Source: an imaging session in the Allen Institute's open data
# Inhibitory neurons in visual cortex hold on to a motionless picture

Turn a pattern of stripes through half a circle and its orientation is unchanged. At most, the light and dark bars have moved. Inhibitory neurons in mouse visual cortex are usually described as broadly tuned cells that pool their neighbours' activity, so they might be expected to ignore such a difference, especially once the picture has stood still for several seconds.

In this mouse they did not ignore it. Four in five of the inhibitory cells imaged distinguished a grating from its half-turned twin, and the population separated twins about as well as it separated perpendicular gratings. The distinction was still there after 15 seconds. It left a faint, orderly map across the cortex, and it weakened when the mouse stopped running. A change of picture, the event the mouse was being trained to report, excited the cells for only a moment and then cut their activity by about a third, or by more than half when the mouse stopped to drink. Much of these cells' activity therefore came between the events of the task.

## The circuit and the experiment

Primary visual cortex contains several families of inhibitory interneurons. From other work, parvalbumin cells supply fast inhibition near the cell bodies of excitatory neurons, and somatostatin cells inhibit their dendrites. VIP cells mainly inhibit other interneurons, and neurogliaform cells spread slow inhibition, notably in layer 1. Here all families were targeted together with the calcium indicator jGCaMP8s, so no cell can be assigned to a family.

A four-month-old male mouse was imaged for an hour, about 11 times a second, at eight depths from 36 to 306 µm beneath a 400 µm square of cortex. This account concerns 236 cell bodies. Another 141 near the image border are left out because many appeared or vanished during the hour, probably through sideways drift. Seven cells that seemed to show in two planes are counted once. Responses are given in points of ΔF/F, the percentage change from a cell's baseline fluorescence. "Inferred firing" is an estimate with the indicator's slow decay removed.

The mouse, head-fixed on a running disc, was in the gratings stage that opens change-detection training. In this protocol a static grating fills the screen (Garrett and colleagues, eLife, 2020). Every 7 to 68 seconds, typically 10, it was replaced by a perpendicular one, and a lick within a second earned water. Licking too early postponed the change. There were 285 changes and 37 sham trials on which nothing changed.

Four gratings were used. Those at 0° and 180° are twins with the same orientation, as are those at 90° and 270°. The task never required telling twins apart. The images themselves were not available, so it is an inference that twins differed in where their bars fell.

## What the cells do while nothing happens

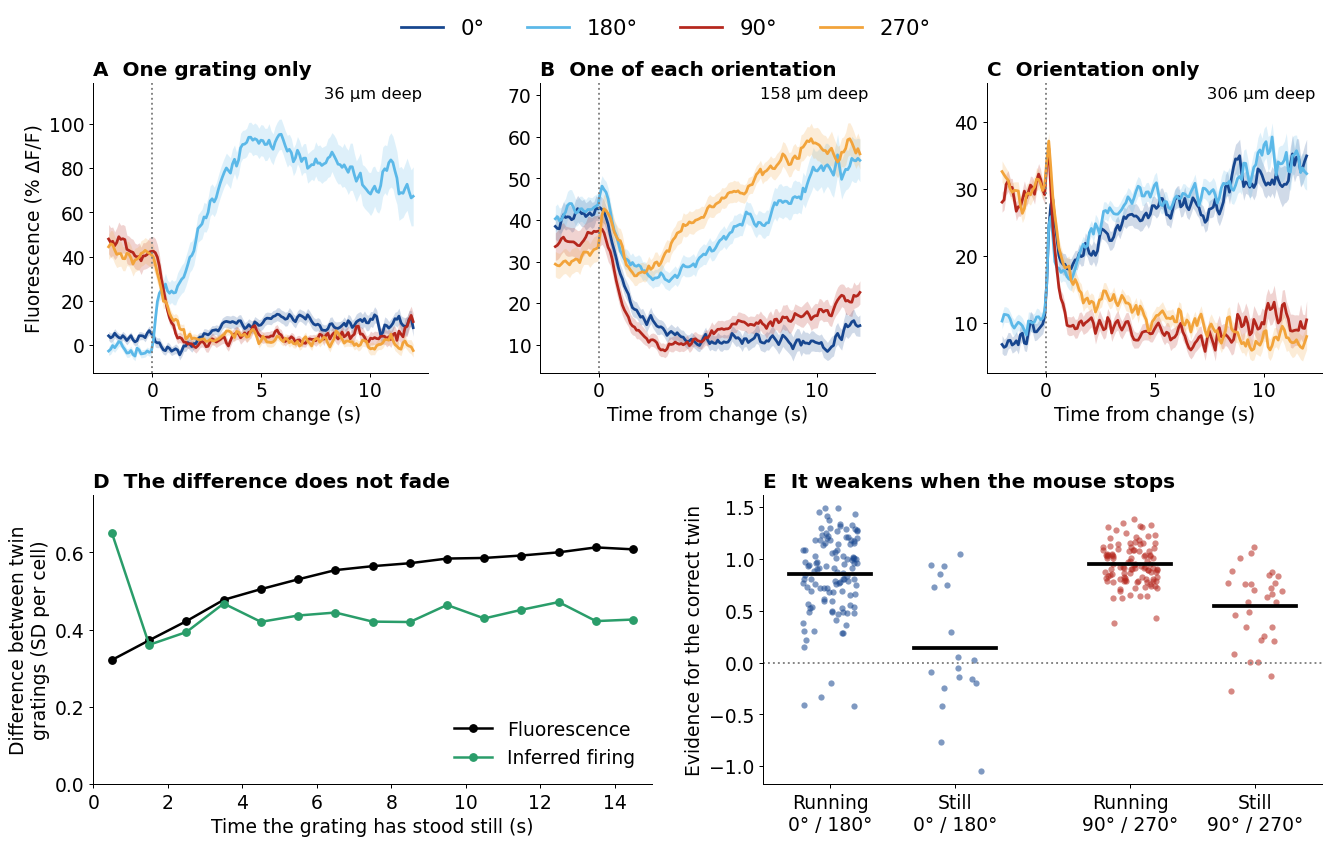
**1. Most interneurons distinguish gratings of the same orientation.** Between 4 and 6.5 seconds after a change, 195 of the 236 cells (83%) responded differently to the members of at least one twin pair. Of these, 131 separated 0° from 180° and 162 separated 90° from 270°. About one cell did so when the grating labels were shifted onto the wrong trials. By comparison, 155 cells distinguished the two orientations.

The figure shows three of the clearest cells. One, at a depth corresponding to layer 1, was strongly active for just one of the four gratings (A). Another preferred one member of each pair (B). The third cared only about orientation (C). Most differences were smaller, with a median of 5 to 6 points between twins. Measured against each cell's own fluctuations, the two twin pairs lay 0.43 and 0.57 standard deviations apart, and perpendicular gratings 0.51 apart.

Together the cells identified which of the four gratings was showing on 95% of held-out trials. Running and licking identified it on 23%, which is chance. Twin preferences were stable between the two halves of the hour (correlations of 0.78 and 0.86). The number of selective cells barely moved after allowing for speed and reward, or after fully subtracting the glow of the surrounding tissue.

The probable mechanism is that many interneurons receive unbalanced input from light-preferring and dark-preferring pathways at particular places in the visual field. A bar lying on such a place would give steady drive that its twin does not. The session cannot say whether that input comes from the thalamus or from nearby excitatory cells.

**2. The picture does not fade, but its lasting pattern takes seconds to form.** Seventy-two gratings stayed up for more than 15 seconds, mostly while the mouse ran. At 12 to 15 seconds, the cells correctly identified 71 of them. In fluorescence, the separation between twins nearly doubled over this time (D), probably in part because calcium accumulates. In inferred firing the separation was greatest at onset, 0.65 standard deviations, although that peak depends on how the decay is removed. It settled to 0.43 by five seconds and was still 0.44 at 12 to 15 seconds.

The lasting signal was not simply the opening response prolonged. The cells' twin preferences in the first second only loosely resembled those at five seconds (correlations of 0.2 to 0.5), which were then largely kept to 15 seconds (above 0.8). Even in inferred firing, the lasting pattern took about three seconds to form.

When a grating was replaced, its pattern of fluorescence halved in about 0.75 seconds and was gone by about four, with no substantial reversal of the kind a negative afterimage would produce. Some other trace lingered, because the previous twin could still be identified on 78 to 87% of trials at four to five seconds, against up to about 60% for a twin not yet shown. Slow calcium clearance and adaptation are both candidates.

A lasting signal needs either inputs that adapt incompletely or an image that is continually refreshed. Small eye movements during running could provide the refreshment, provided they are narrower than a bar. That is a guess, since no eye recording was available.

**3. The distinction weakens when the mouse stops.** While the mouse ran, the cells told 0° from 180° on 113 of 117 trials. While it stood still, the same pattern gave the right answer on 9 of 18, no better than a coin (E). The other pair was more robust, with 108 of 108 correct during running and 28 of 30 at rest, although its signal shrank by about 40%. About half the still trials followed a reward. Still periods were also concentrated early in the hour, but the contrast held within the first 15 minutes: for 0° against 180°, 16 of 17 running trials were correct and 5 of 11 still ones.

Running is known to raise the gain of visual cortex, and here 181 cells (77%) were more active during running and only six less active. Lower gain at rest could explain a weaker signal, but it does not readily explain why one pair seemed to suffer more. Gaze might. Head-fixed mice move their eyes mostly horizontally, by 10 to 20 degrees (Meyer and colleagues, Current Biology, 2020). A sideways shift moves vertical bars across the retina and leaves horizontal bars where they were. If 0° and 180° were the vertical pair, as is conventional, a displaced gaze at rest could produce this asymmetry. The idea is untested, and with so few still trials the asymmetry itself is uncertain.

## The stripes leave a map

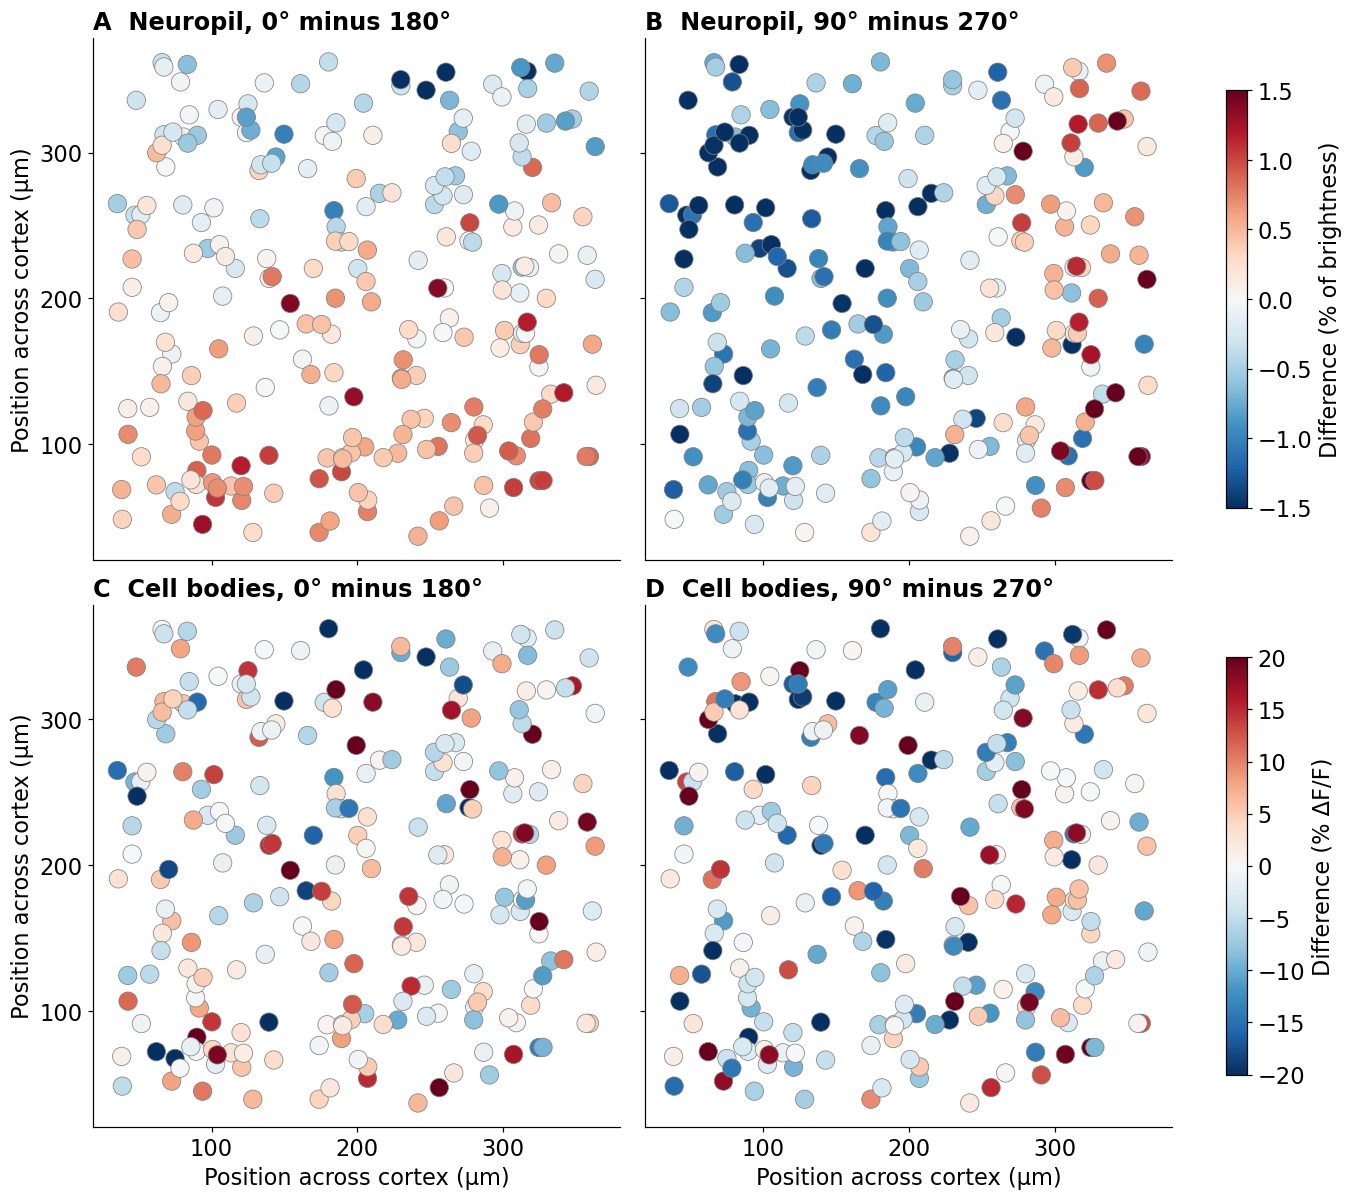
**4. Twin preference is orderly in the mesh of inhibitory fibres and scattered among cell bodies.** Each dot in the figure is one cell's location seen from above, with all depths overlaid. The upper panels show the neuropil around each cell, the tangle of labelled axons and dendrites belonging to many interneurons.

On one side of the field the neuropil was brighter for 0°, and on the opposite side for 180° (A). The other pair also formed a gradient, turned 71° from the first (B). The gradients were shallow, about 0.4 and 0.7% of brightness per 100 µm, but regular: preference correlated with position at 0.69 and 0.66. Each gradient kept its direction to within 6° between halves of the session, and to within 35° at all eight depths.

The cortex's map of visual space predicts this arrangement. Neighbouring places in cortex look at neighbouring places on the screen, so moving the bars should favour one strip of tissue over the next. Rotating the bars should rotate the strips. The gradients are thus the best evidence here that twins differed in bar position. They took up to about a second to develop, which argues against screen light leaking into the microscope. Local changes in blood volume could still contribute to a signal this small.

Cell bodies followed the map only loosely (C, D). Position accounted for 3 to 5% of the variation in their twin preferences, against about 45% in the neuropil, and adjacent cells often preferred opposite twins. The cell bodies' selectivity therefore cannot simply be borrowed from their surroundings. Cells in the upper four planes followed the neuropil's gradients moderately (correlations of 0.38 and 0.32), while deeper cells hardly did (−0.04 and 0.15). That split was noticed after the fact and needs repeating. Probably each cell has its own arrangement of light and dark inputs, and a shared bias emerges only when many cells' fibres are summed.

Moment-to-moment fluctuations were also only mildly local. With the average effects of stimulus, running and licking set aside, cells in the same plane correlated at 0.18 when 15 to 50 µm apart and about 0.12 when more than 250 µm apart. This suggests a widespread common input with a small local addition.

## What a change does

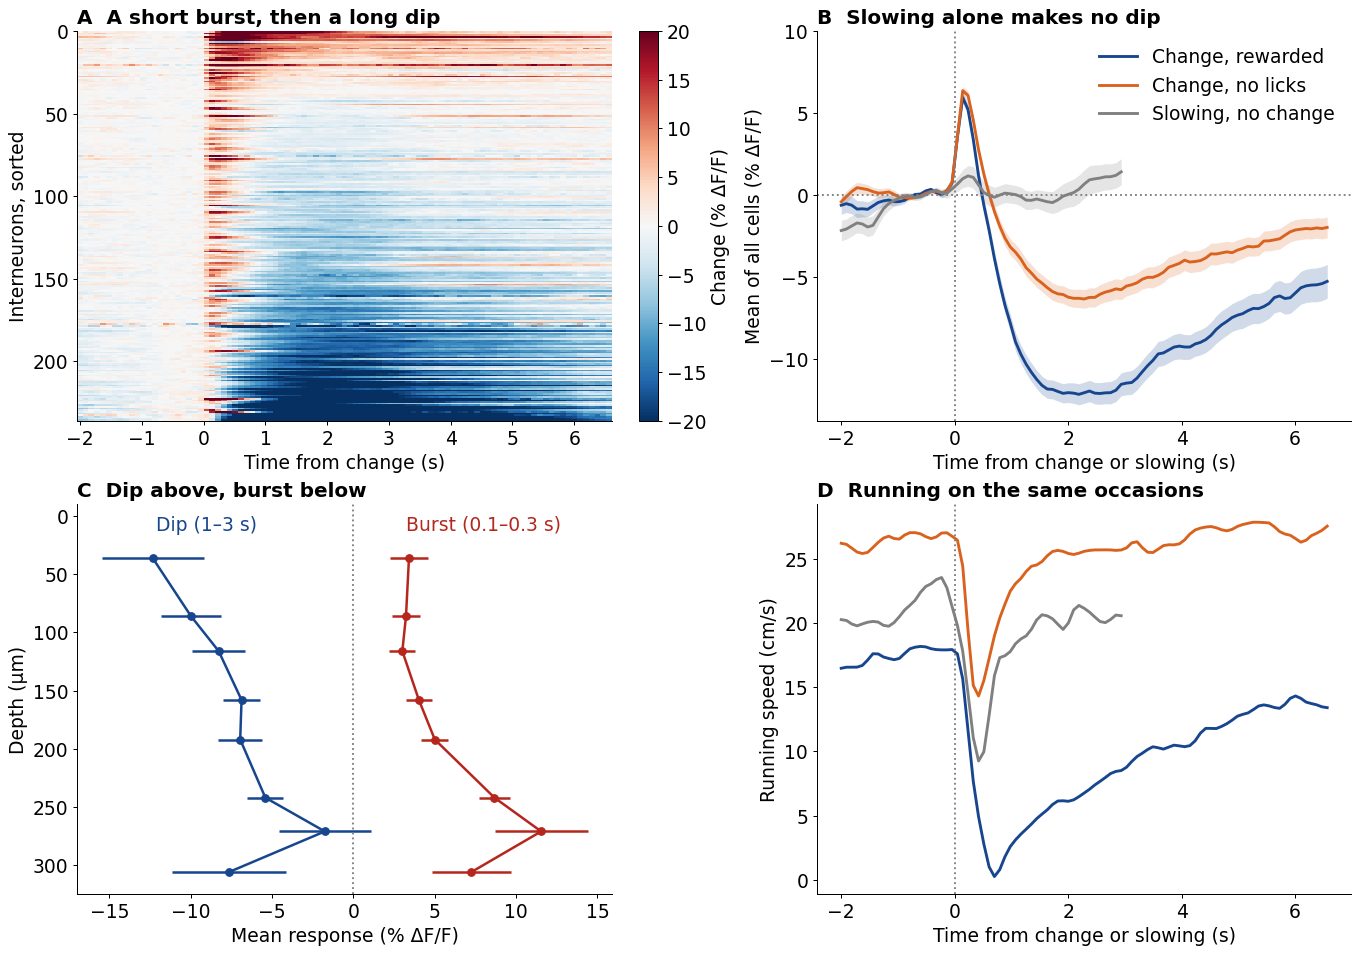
**5. A new grating brings a short burst and then a long dip.** Activity began to rise 30 to 60 milliseconds after the recorded change and peaked within 0.2 seconds. This burst involved 172 cells (73%). One to three seconds later, 185 cells (78%) were below their level before the change and only 36 (15%) remained above it (A). About half the population, 123 cells, showed both burst and dip. Sham trials produced neither.

Inferred firing rose to 1.8 times its previous level, fell to about half between 0.5 and 2 seconds, and recovered by about five seconds. It fell to 65% when the mouse ran on without licking and to 41% on successful trials. Fluorescence took about ten seconds to return.

The obvious rival explanation is movement, because these cells are more active during running and the mouse slowed at changes. Movement does not account for all of it (B, D). On 110 changes when the mouse was running and never licked, its speed fell briefly from 27 to 16 cm/s, and the population dipped by 5.5 ± 0.5 points (mean and standard error). On 47 occasions when the mouse slowed by itself, from 22 to 11 cm/s, the population did not dip (+0.3 ± 0.6). Isolated bouts of licking produced no dip either. The dip was undiminished on the 62 lick-free changes after which the mouse promptly regained its speed.

Behaviour nevertheless mattered. On successful trials, when the mouse halted to drink, the dip was twice as deep, at 11.4 points. Part of that gap arises because most lick-free changes came late, when activity started lower; in mid-session the two dips were 12.7 and 9.5 points. Halting alone may not explain the rest, since 20 spontaneous halts produced no dip.

On the ten lick-free changes when the mouse was standing still throughout, no dip was detectable (−0.5 ± 1.9), but the cells started from less than half their usual level. Changes with free rewards likewise brought a dip only when the mouse had been running. The simplest reading is that running sustains a high level of interneuron activity and a fresh grating knocks it down. A brief shift of arousal triggered by the change remains a possible contributor.

**6. Dip and burst favour different cells and depths.** In the three planes down to 116 µm, the burst averaged 3.2 points and the dip 10.0. In the three planes from 242 µm down, the burst averaged 9.0 and the dip 5.1 (C). The burst remained twice as large at depth when scaled to each cell's variability. The dip followed depth more loosely, and the deepest plane partly reversed both trends. A stronger burst at depth fits greater closeness to layer 4, where most thalamic input arrives.

The cells that gained most from running tended to dip most (rank correlation 0.44). Cells that dipped were 15 points more active during running than at rest, whereas the 36 cells that stayed excited gained only 4.

When the session's last grating ended and the screen presumably went blank, the mouse kept running at 40 cm/s. Over the next ten seconds the dipping cells rose to 33 points, against an average of 17 in the preceding ten minutes. This happened only once, but it suggests that the grating had been holding them down.

Other work offers a circuit for this. VIP cells are active during running and suppressed by high-contrast gratings, which drive somatostatin cells, and the two families inhibit each other (Millman and colleagues, eLife, 2020). VIP and parvalbumin cells also grow more active over ten seconds of continued stimulation (Heintz and colleagues, Nature Communications, 2022). A fresh grating might therefore recruit a minority of interneurons that suppress the rest, with the rest escaping as the minority adapts.

The dip is too widespread to belong to VIP cells alone, however. A fall in local excitatory activity, withdrawing drive from all families at once, would fit equally well. A survey using drifting gratings found most interneuron families predominantly excited (Bugeon and colleagues, Nature, 2022), but its gratings lasted only half a second, about the span of the burst here. Here, moreover, each grating replaced another that was already driving the cells.

## Changes the mouse registers but does not report

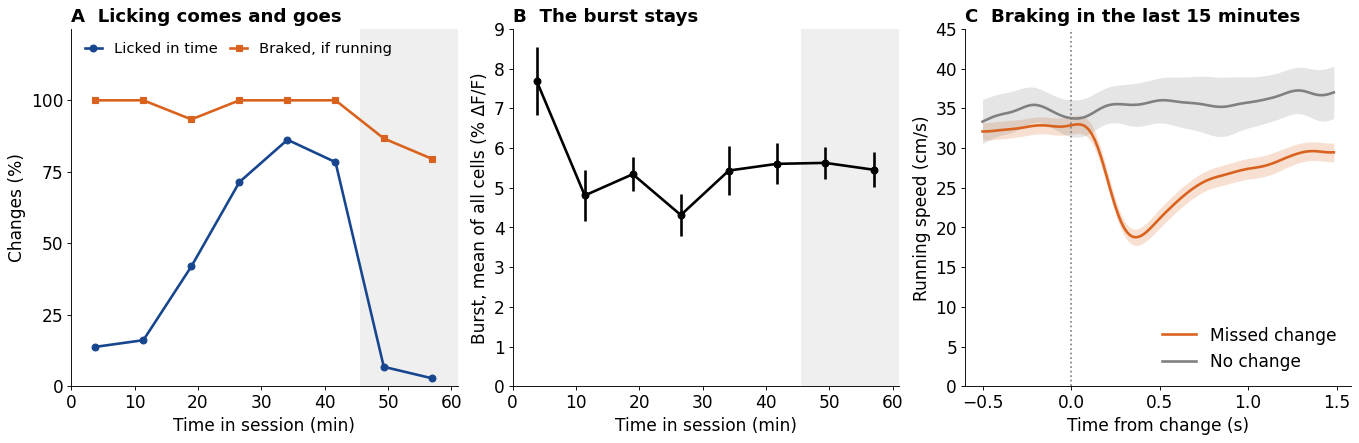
**7. The burst and a brief braking response continue when licking stops.** The mouse's performance rose and collapsed within the hour (A). Leaving aside 13 changes with free rewards, it licked in time for 22% of changes in the first 20 minutes, 74% in the next 25, and 5% in the last 15 (shaded). It licked on 3 of the 37 sham trials, all among the 10 in that middle stretch.

The burst did not follow this course (B). It was somewhat larger in the opening minutes and then stayed level. It averaged 5.2 points on hits and 5.6 on misses, a difference within the noise. In the middle of the session, neither the pattern of the burst across cells nor their activity just before the change reliably predicted whether the mouse would lick.

The mouse's legs showed that missed changes were being registered. When it was running, it slowed by more than a fifth on 114 of 130 missed changes (88%), against 6 of 35 sham trials (17%). Even in the last quarter of an hour it braked at 61 of 75 missed changes. Its average speed dropped from 33 to 19 cm/s within 0.4 seconds, and then it ran on (C).

Most misses therefore reflect a failure to act on a signal that had reached both cortex and the motor system. The late collapse came after about a millilitre of water and may reflect satiety. The braking resembles the innate arrest that sudden light evokes through the superior colliculus (Visser and colleagues, Cell Reports, 2024), although it could also be a learned first step towards drinking. One session cannot separate these, nor tell whether the early improvement was learning or warming up.

## What this adds up to

In this one mouse, early in training, the inhibitory population carried three signals on different timescales. A burst lasting a fraction of a second marked each change, whether or not the mouse reported it. A dip lasting seconds followed, strongest near the surface and in cells that running excites. As it passed, a cell-specific pattern settled in and, while the mouse ran, identified the picture for as long as it could be followed, including a detail that earned no reward.

Excitatory cells were not recorded, so the consequences are conjecture. Steady inhibition matched to a steady picture could cancel input that is no longer news, and its withdrawal after a change could give the new picture a few seconds of freer passage. That idea predicts that excitatory activity is high during the dip and declines as the interneurons recover. If it instead falls and recovers with them, the dip is more likely a quieting of the whole circuit.

